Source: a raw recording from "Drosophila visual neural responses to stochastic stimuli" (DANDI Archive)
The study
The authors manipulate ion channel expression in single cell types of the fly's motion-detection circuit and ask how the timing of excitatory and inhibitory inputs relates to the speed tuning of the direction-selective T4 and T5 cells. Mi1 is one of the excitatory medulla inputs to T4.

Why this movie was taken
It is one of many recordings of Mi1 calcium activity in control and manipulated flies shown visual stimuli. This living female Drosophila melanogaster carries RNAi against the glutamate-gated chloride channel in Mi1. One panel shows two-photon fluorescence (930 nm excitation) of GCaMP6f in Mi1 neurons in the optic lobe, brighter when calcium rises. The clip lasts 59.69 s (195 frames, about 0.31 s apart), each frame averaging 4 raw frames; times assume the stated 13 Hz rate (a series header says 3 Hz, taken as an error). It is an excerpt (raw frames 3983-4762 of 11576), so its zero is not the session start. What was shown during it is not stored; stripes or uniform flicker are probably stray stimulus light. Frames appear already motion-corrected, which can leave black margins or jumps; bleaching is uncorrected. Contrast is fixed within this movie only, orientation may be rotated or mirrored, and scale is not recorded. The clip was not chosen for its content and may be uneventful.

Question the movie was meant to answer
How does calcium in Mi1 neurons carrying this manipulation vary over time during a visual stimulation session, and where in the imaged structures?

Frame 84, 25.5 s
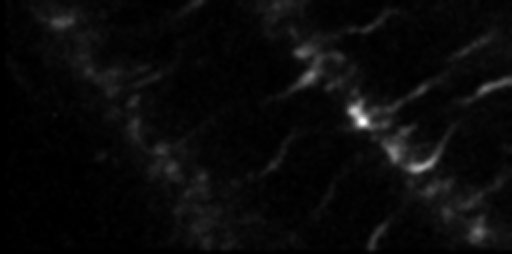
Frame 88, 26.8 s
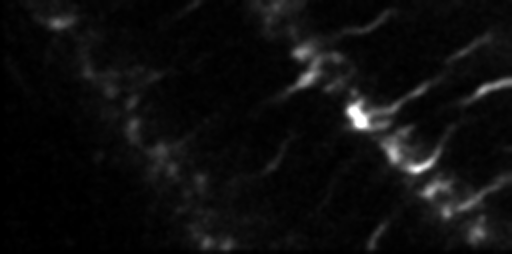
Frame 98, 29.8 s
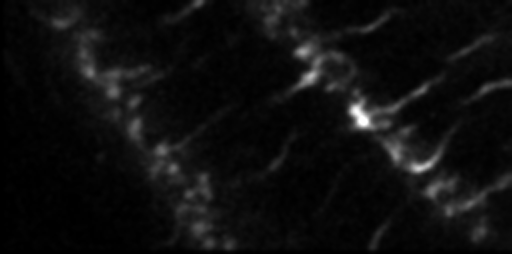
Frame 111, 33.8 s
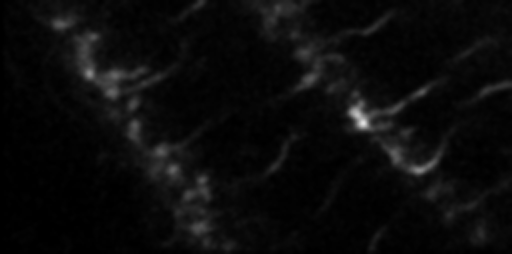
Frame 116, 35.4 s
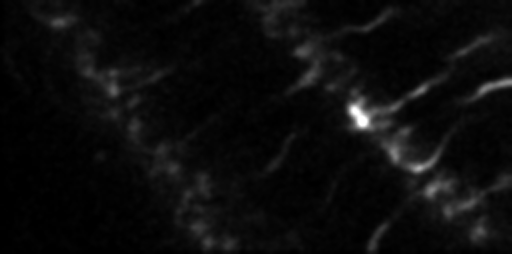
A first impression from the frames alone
M5-like arbors run opposite to the Mi1 terminals across repeated 10 s cycles. The frames show the M5-like arbors bright while the terminals are faint (26.8-28.9, 35.4-39.1, 45.8-47.7 and 55.4 s) and dim while the terminals are bright (22.5, 42.5-44.3 and 52.6 s). Mi1 is known as an ON cell, and the notes say both bands rose together in two other flies. Inference: light-evoked calcium may have opposite sign in dendrites and terminals, for example if a chloride conductance near M5 is altered by the knockdown. Alternatives are columns with different visual input, or a tilt locked to the stimulus. The M5 outlines stay recognisable in both states, which weakens simple defocus without excluding it.

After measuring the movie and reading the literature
Opposite 10-second swings in part of a layer
In one fly, 4 of 7 measured patches of the branch layer brighten while the visible nerve endings dim every ten seconds, but only 2 of the 4 keep a clear opposite swing once tissue movement is allowed for, no branch was followed into those endings, and one unmanipulated fly shows a weaker, smaller version.

The tests that would decide this, tracing single Mi1 cells in depth with a calcium-insensitive marker and a known stimulus, cannot be run on these files. What follows is therefore about patches in one plane, not about compartments of a cell.

The terminals rise and fall every 10 s. Four of seven M5 ROIs swing oppositely, two have no consistent swing, including the ring named by the reader, and one is in phase in six of six cycles. Averaging the whole M5 band nearly hides the effect. The opposition is a gradient along M5.

Movement explains part of it. The image shifts in step with the cycle, more than in the other five movies. Allowing for motion estimated within each phase takes M5c and M5d from -0.19 and -0.22 to -0.07 and -0.04; their uncorrected components did not exceed the largest at other frequencies. M5e and M5f keep -0.18 each, so two of seven ROIs retain a clear opposite swing. Preserved shapes and neurite tips argue against gross defocus, and calcium itself could bias the motion estimate.

The visible M5 arbors could not be linked to the visible terminals: the M5b neurite fades and a separate neurite of opposite sign enters the terminals. Different cells crossing the plane is my inference. Fast signals share sign with terminals in M5c/d, but hardly exist in M5e/f, so opposite polarity is not excluded where the effect is most robust.

The knockdown explanation fares badly. Both other knockdown flies are in phase, as is one control; the ShDN fly is a weak test. The other control has one of four M5 ROIs and one of two distal neurites opposite, in six of six cycles, robust to motion. That counts against movement as the sole cause and for either different visual drive or a compartment effect unrelated to knockdown.

Nearest opened work reports Mi1 calcium in dendritic layers as ON, and no change in M1 ON responses after Mi1-specific GluCl knockdown. The source paper was not accessible.

I put unmatched columns or depths plus locked movement at about 75%, opposite calcium within the same cell at about 12%, and a knockdown cause at about 4%. Frame averaging and smoothing cannot create a 10 s antiphase; the six-cycle excerpt may over-represent it.

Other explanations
(1) Movement/tilt as main cause, about 30%: supported for M5c/d; poorly for M5f or the control's patches. (2) Columns with different visual drive, about 45%: gradient along M5, cells not traceable, motion-robust version in a control; against, 0 of 6 terminal ROIs negative and stimulus unknown. (3) Opposite slow calcium in dendrite and terminal of the same Mi1, about 12%: negative ROIs are only M5 or distal in both flies, and M5e/f lack shared fast signals; against, M5a in phase, ring flat, no cell traced, 3 of 5 other movies uniformly in phase. (4) Caused by GluCl knockdown, about 4%: 2 of 2 other knockdown flies in phase, 1 of 2 controls partly antiphase. (5) Processing (below), bleaching or stray light, about 4%. (6) Other labelled cells or unhealthy tissue, about 5%, untested.
Processing: averaging 4 raw frames (0.31 s) cannot create a 10 s antiphase by aliasing at the stated rate; smoothing and 2x enlargement cannot either. Upstream motion correction cannot remove depth change. The excerpt (780 of 11576 raw frames, about 6 cycles) may over-represent this state.

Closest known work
PMC6845231 (passages opened) is nearest: Mi1 GCaMP6f in M1, M5 and M9/10 with 5 s full-field flashes; Mi1 calcium in M1/M5 has polarity opposite to the glutamate signal there, i.e. ON. Mi1-specific GluClalpha RNAi left M1 ON responses not different from control. Same cell, sensor and target gene; differs in that the knockdown was imaged in M1 only and no M5-terminal antiphase appears in passages read. Left as new: only the patchy slow antiphase in 2 of 7 M5 ROIs of one knockdown fly and a smaller patch in one control, cause unknown. PMC13211874 (passages opened): Mi1 sustained ON response, fast ON/slow OFF receptive field; no layer antiphase in passages read. PMC6079023 (passages opened): Mi1 calcium in M8-10 only. PMC7655108 (passages opened): Mi1 dendrites in M1 and M5; receptor tagging, not this effect.

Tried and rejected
Whole-band averaging: no clear antiphase. A rule for the whole layer: rejected, 4 of 7 ROIs. Movement as a complete cause: removes most of M5c/d, not M5f. Knockdown-specific cause: 2 of 2 other knockdown flies in phase. Sign flip along one neurite: path crosses a gap between offset neurites, so rejected. Shape and tip position as depth gauges: little change, axp1 tip shifts slightly; modest defocus not excluded. Same-sign fast signals as an argument for all of lower M5: rejected for M5e/f. Failed script rerun. Not runnable: full recording, tracing in depth, red marker.

